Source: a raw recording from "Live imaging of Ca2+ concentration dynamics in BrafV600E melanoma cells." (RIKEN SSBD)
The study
The authors ask what triggers Ca2+ transients in mouse tumour cells, used as a proxy for prostaglandin E2 secretion. The archive holds intravital two-photon movies of tumours, wide-field movies of cultured melanoma cells, and whole-mouse bioluminescence.

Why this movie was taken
It is one of a set of 3-minute recordings of parental or Tbxa2r-knockout cells, taken in sequence in six dishes as medium and then thromboxane receptor agonists were added. This is a medium-only control in knockout cells, which lack the thromboxane A2 receptor; no earlier step in this dish is listed. The BrafV600E mouse melanoma cells are serum-starved and express GCaMP6s. Wide-field fluorescence, 40x; 19 frames about 10 s apart (4 s exposure), 0 to 180 s; 0.568 µm per pixel. The moment of addition is not recorded (inferred: around the start). Left: GCaMP6s in grey, brighter when cytosolic Ca2+ rises, fixed contrast, gamma 0.7. Right: dF/F of the same field, black (0) through red and yellow to white (1 or more). F is each pixel's 20th percentile over the movie, background included; field-wide brightness changes were subtracted. Movement and focus shifts also appear in dF/F; a rise lasting the whole movie does not. Frames were binned 5 x 5, hot pixels rejected, and lightly smoothed.

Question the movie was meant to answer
Does cytosolic Ca2+ change in Tbxa2r-knockout cells given medium alone, and if so, where and when?

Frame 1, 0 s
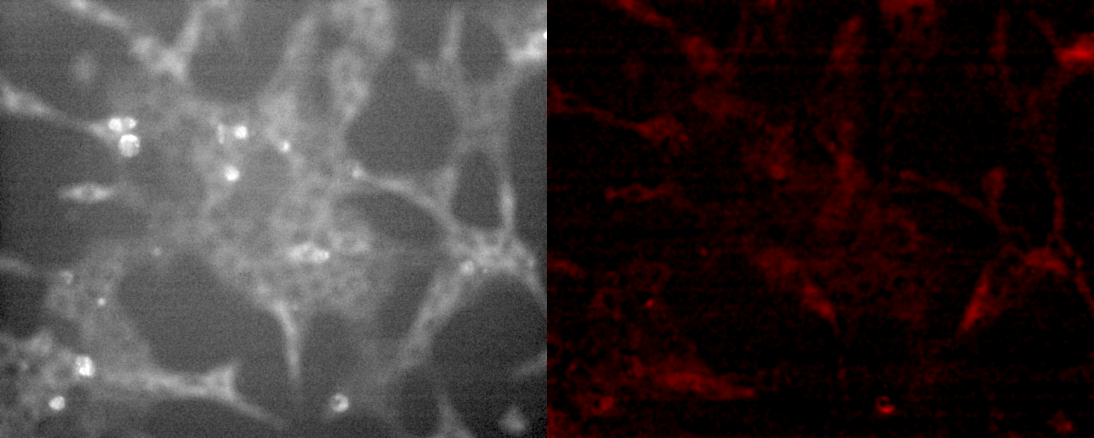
These BrafV600E melanoma cells form a patchy sheet, with crowded bodies joined by long tapering processes across cell-free gaps. GCaMP6s fills their cytoplasm and reports free Ca2+, which resting cells generally hold near 100 nM by pumping it into the ER and out across the plasma membrane. In other cells, thromboxane A2 acts through its receptor, Gq and phospholipase C to make IP3, which releases ER Ca2+; the Ca2+ can then activate cytosolic phospholipase A2 and free arachidonic acid for prostaglandin E2 synthesis. These cells lack that receptor, but other routes should remain, such as ATP receptors and mechanosensitive channels, which fluid addition alone could engage. Medium therefore tests for spontaneous or handling-evoked Ca2+ signals.

At the start the cells look close to rest. GCaMP6s is dim and fairly even through the sheet, and dF/F is low, slightly raised along many processes and cell margins and strongest in one cell at the upper right edge of the field. That cell may be in a small Ca2+ rise; the weak, widespread excess could be Ca2+ settling after handling, or bleaching or focus drift. The compact, very bright round bodies are probably dying cells or debris, since most barely register in dF/F.

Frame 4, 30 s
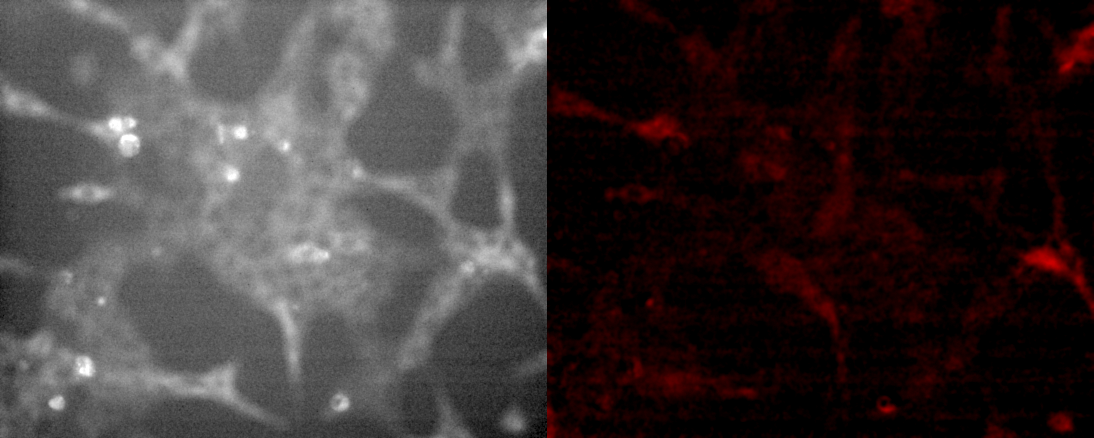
Single cells are raising and clearing Ca2+ on their own schedules, so losing the thromboxane receptor has not abolished Ca2+ signalling. In the arm sloping down from the right-hand junction, dF/F is already raised at 0 s, peaks near 10 s, drops by 20 s and is almost gone at 30 s, a time course that fits pumping by SERCA and the plasma-membrane Ca2+ ATPase. A thin process near the right edge flashes at 10 s only. The cell at the junction itself rises over the first 10 to 20 s and stays up, while the left-hand cell beside the bright round bodies climbs slowly and steadily from 0 to 30 s. The upper right cell stays raised, and by 30 s a process beside it at the field edge is brightening too. In the lower central cell, the signal peaks at the base of its process at 10 s, then fades as it extends faintly along the process, perhaps by Ca2+ diffusion.

These rises are small in raw GCaMP6s. Their staggered peaks, with no travelling front, argue against one synchronous response to medium, and those already under way at 0 s began before imaging. Spontaneous IP3-driven release or local ATP or stretch could cause them. The weak sheet-wide excess has hardly changed.

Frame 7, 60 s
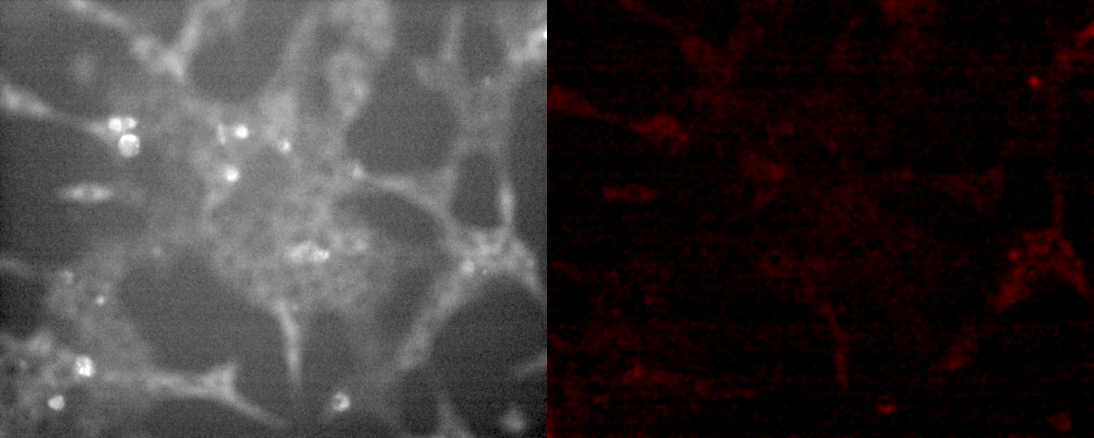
The strongest early Ca2+ rise peaks and ends at the upper right edge, and most of the other raised cells are also clearing, each on its own schedule. The edge process roughly doubles its signal by 40 s, to a dF/F near 0.4 and plainly visible in raw GCaMP6s, then falls by about half by 50 s; the neighbouring cell body has been fading since 30 s. The left-hand cell peaks around 40 s and has largely recovered by 60 s. The junction cell holds its rise until 40 s, then weakens over the next 10 s, probably as SERCA and plasma-membrane pumps outpace release. Its signal also shifts: by 60 s a weak rise covers the top of the sloping arm. That could be Ca2+ or IP3 spreading, or a second local release. In the lower central cell, the process outlasts its fading base, peaking at 40 to 50 s, consistent with the suggested spread along it.

A compact spot leaves the upper right cell's margin and travels steadily away at roughly 0.6 µm/s. This is probably a moving vesicle or debris, since intercellular Ca2+ waves run far faster, about 9 to 23 µm/s in cultured astrocytes (PMC5640625).

No new sheet-wide response to medium appears. The faint sheet-wide excess is fading, but most of the bright, probably dead bodies fade with it, so bleaching or lamp drift explains it better than Ca2+ settling.

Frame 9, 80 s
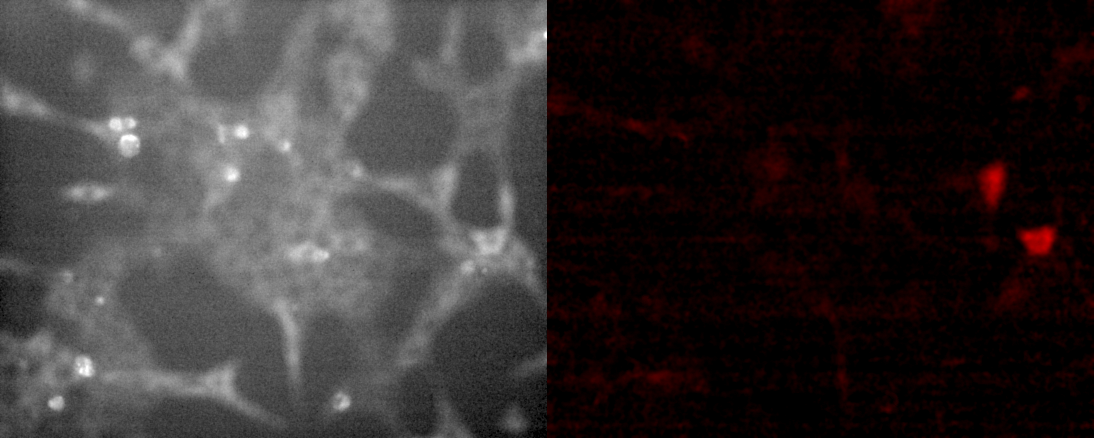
Two neighbouring cells now fire Ca2+ transients that fill their whole bodies, while the earlier weak rises run down. A compact, sharp-edged cell at the right-hand junction, only slightly raised at 60 s, rises by 70 s and strengthens by 80 s. The triangular cell across the small gap, about 42 µm away centre to centre, rises only between 70 and 80 s. Both also brighten in raw GCaMP6s without changing outline, so movement is an unlikely cause. Rises this fast probably reflect ER release through IP3 receptors, perhaps with Ca2+ entry.

Their closeness and order could mean that the first cell signals to the second, for example by ATP. Timing does not exclude this: ATP-carried waves in cultured astrocytes move at about 9 µm/s (PMC5640625) and would cross this distance in about 5 s, less than one frame interval. But the arm between them stays nearly dark and coincidence is possible. The weak rise around the junction cell fades as it fires, so the junction probably holds several cells, and the earlier "shift" may have been separate cells responding.

Elsewhere the left-hand cell and lower central process approach baseline. Such local firing in medium needs no thromboxane receptor.

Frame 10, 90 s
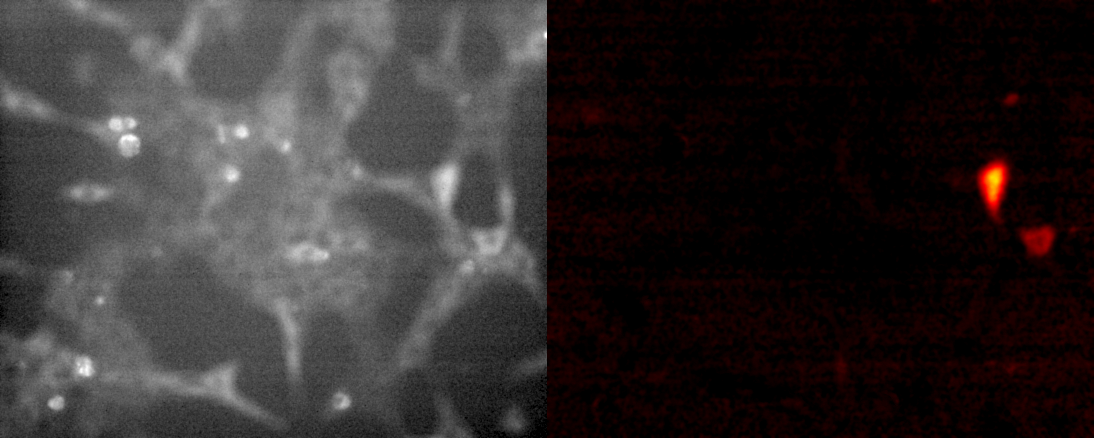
The triangular cell is now in a full Ca2+ transient, while the junction cell that fired first is just beginning to clear its own. Over 10 s, the triangular cell's dF/F more than doubles, to about 0.6 at its brightest and about 0.4 across the body, and its body and short taper become plainly brighter in raw GCaMP6s. The steepening could mean regenerative release, with Ca2+ sensitising IP3 receptors to release more, but a single intermediate point may simply have caught the upstroke, and GCaMP6s itself responds steeply to Ca2+. The fainter tip may simply be thinner, with more background in its F.

The second response exceeds the first, which argues against passive Ca2+ leakage from the junction cell. A relayed signal such as ATP remains possible, but other cells around the gap stay quiet, so a diffusing signal would need an unusually sensitive target. The transient also stops at the process running toward the sheet, with no sign of onward spread.

Elsewhere the earlier weak rises are essentially gone, so the strong Ca2+ rises remain confined to single cells.

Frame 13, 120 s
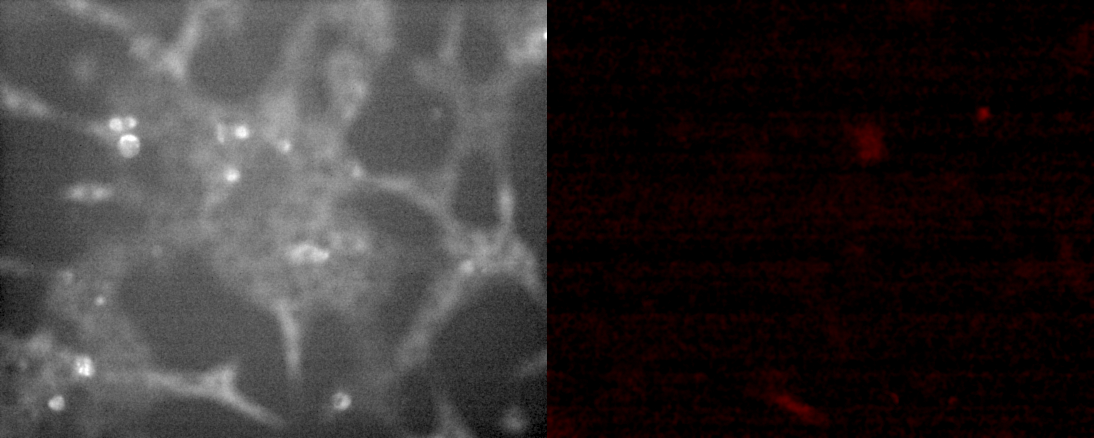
The triangular cell has ended its Ca2+ transient without passing it on: its dF/F falls by about 60% between 90 and 100 s and is near baseline by 110 s. It therefore cleared a large load in about 20 s, probably through SERCA and plasma-membrane pumps once IP3 receptors closed. It rested afterwards with its outline unchanged, which argues against both cell death and sustained Ca2+ entry.

The junction cell also recovers. At 100 s its signal dims to a patchy haze, with faint bands along the arms and lower central process. Spread into neighbours is possible, but such scattered edges could reflect a slight focus shift.

Two new weak rises follow elsewhere. The long tail of the lower triangular cell brightens from 100 s and keeps climbing. A patch of sheet beside the upper gap follows at 120 s, after a small spot about 20 µm from its centre brightened at 100 s and faded; whether the spot belongs to the same cell is unclear. Both rises are far from the earlier pair, favouring independent local activity over a relay.

The travelling spot now crosses the cell-free gap, so it is probably drifting debris or an extracellular vesicle, not a Ca2+ wave.

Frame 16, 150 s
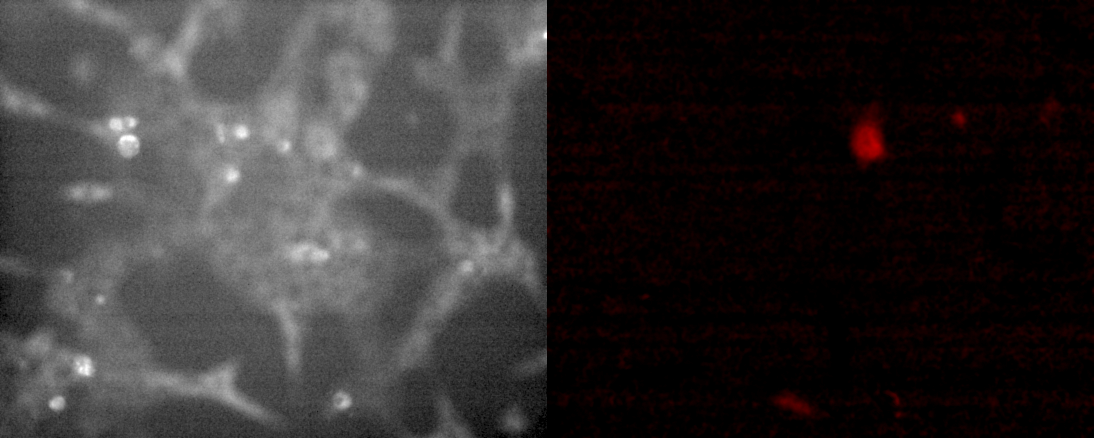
A cell embedded in the sheet beside the upper gap now fires a full Ca2+ transient, which began as the weak rise at 120 s. It brightens strongly by 130 s, peaks at 140 s with dF/F near 0.5 and falls to roughly half by 150 s, and its rounded body stands out in raw GCaMP6s without moving. Here the small rise clearly precedes the jump, as regenerative IP3-driven release would predict, followed by pumping by SERCA and the plasma membrane.

Although this cell is surrounded by others, they stay dark, so any IP3 or ATP that leaves it does not visibly recruit them. That further weakens the relay idea for the earlier pair.

A process near the right edge rises briefly at 140 s and is nearly gone by 150 s, its upper end fading last. It is the same process that flashed at 10 s, so this site fires repeatedly. The lower triangular cell's tail stays raised. It is brighter in raw GCaMP6s too and has not visibly shifted sideways, so prolonged local Ca2+ entry or slow release fits better than movement. This late, scattered firing points to spontaneous activity rather than a shared response to medium.

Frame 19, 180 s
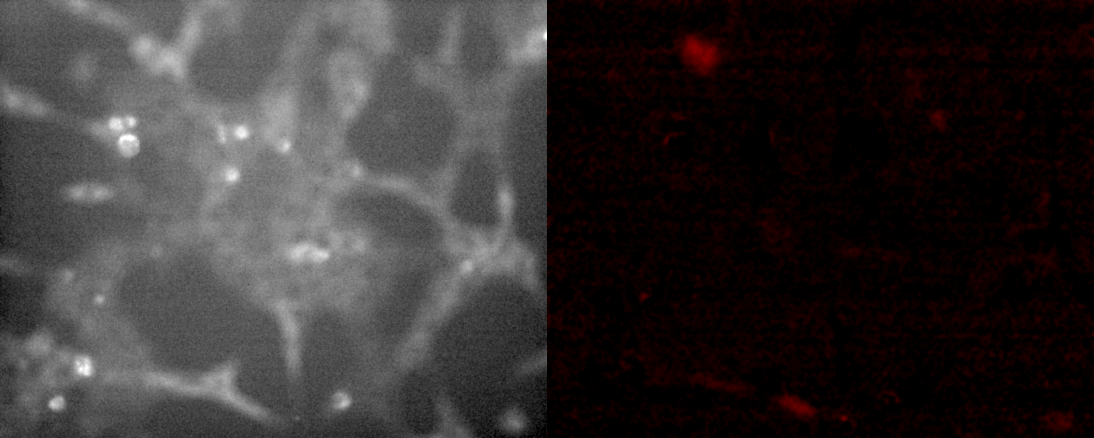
A fresh Ca2+ transient starts as the recording ends, in the cell at the upper left junction. It is barely above background at 170 s, then its dF/F jumps by 180 s and its body brightens in raw GCaMP6s without an obvious outline change. Probably IP3 receptors have opened in this cell, but its peak and recovery go unrecorded. The sheet cell beside the upper gap had already returned to baseline by 160 s, probably through SERCA and plasma-membrane pumping. It lies roughly 110 µm away, and the cells between stay quiet, so a relay is unlikely.

The lower triangular cell's tail stays raised, and its opposite process brightens weakly at 170 s and less at 180 s. The tail still lies where it did, so slow Ca2+ entry is more likely than movement, though a change in thickness or focus remains possible.

Over three minutes in medium, then, Ca2+ rises in scattered single cells at different times, with no sheet-wide response. This firing cannot require the thromboxane receptor; whether it drives prostaglandin E2 secretion is not tested here. It need not: in kidney epithelial cells only about one Ca2+ transient in ten was followed by a detectable prostaglandin response in neighbours (PMC10945702).

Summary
These serum-starved melanoma cells probably keep cytosolic Ca2+ low by pumping, and single cells interrupt that rest with brief rises. GCaMP6s reports the rises; their source was not tested, but their speed and recovery fit ER release through IP3 receptors followed by SERCA and plasma-membrane pumping. From 0 to 60 s, several cells and processes showed weak, staggered rises, some already under way at 0 s; the strongest, in a process at the upper right edge, reached a dF/F near 0.4 at 40 s. A faint sheet-wide excess faded as the whole field, including cell-free areas and probably dead bodies, dimmed by about a tenth, so bleaching or lamp drift probably explains most of it. Whole-cell transients followed. The junction cell rose by 70 s, and its triangular neighbour, about 42 µm away, peaked near 90 s (dF/F about 0.6) and was almost at baseline by 110 s. A cell beside the upper gap began weakly at 120 s, peaked at 140 s and recovered by 160 s. A right-edge process flashed at 10 s and again at 140 s. The upper left junction cell jumped at 180 s, so its recovery was not recorded. The lower triangular cell's tail stayed raised from 100 s. No wave crossed the sheet.

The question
Yes: Ca2+ changes in Tbxa2r-knockout cells in medium alone, in scattered single cells at different times. The frames at 70 to 100 s, 120 to 150 s and 180 s show this best, because the cells also brighten in raw GCaMP6s without changing outline. Most early weak rises (0 to 60 s) are less certain. The movie answers where and when clearly, but cause only partly. Without a pre-addition recording or exact addition time, spontaneous firing cannot be separated from a delayed handling response. Two companion recordings favour spontaneous firing: a parental cell with nothing added fired and cleared in about 20 s after its peak, and in this same dish minutes later the triangular cell and right-edge process rose again, though after medium too. Field-wide subtraction could also hide a uniform or sustained rise. One field cannot show how knockout changes the firing rate.

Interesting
1. The cell beside the upper gap, and more weakly the compact junction cell, rose slightly before jumping. IP3 receptors may cross a threshold for regenerative release. Moderately sure of the pattern, unsure of the mechanism, because sampling is every 10 s and GCaMP6s responds steeply to Ca2+. Test with faster imaging, IP3 receptor or phospholipase C inhibitors, and Ca2+-free medium.

2. Strong transients stayed within single cells despite crowding, although the junction and triangular cells fired in sequence. Coupling may be weak, with the pair either a short-range ATP relay or coincidence. Confident that no wide spread occurred, unsure about the pair. Test with apyrase, P2 receptor or gap-junction blockers, single-cell uncaging of IP3, and pair statistics across many fields.

3. The lower triangular cell's tail stayed raised for at least 80 s, far longer than the body transients, and was again raised, then falling, when the next recording of this dish began. Stretch-activated channels or store-operated entry might sustain local Ca2+. Moderately sure the rise is real, because the tail did not shift sideways, but a change in thickness or focus is not excluded and the mechanism is a guess. Test with a Ca2+-insensitive cytosolic marker for ratio imaging, then Piezo1 or Orai blockers.

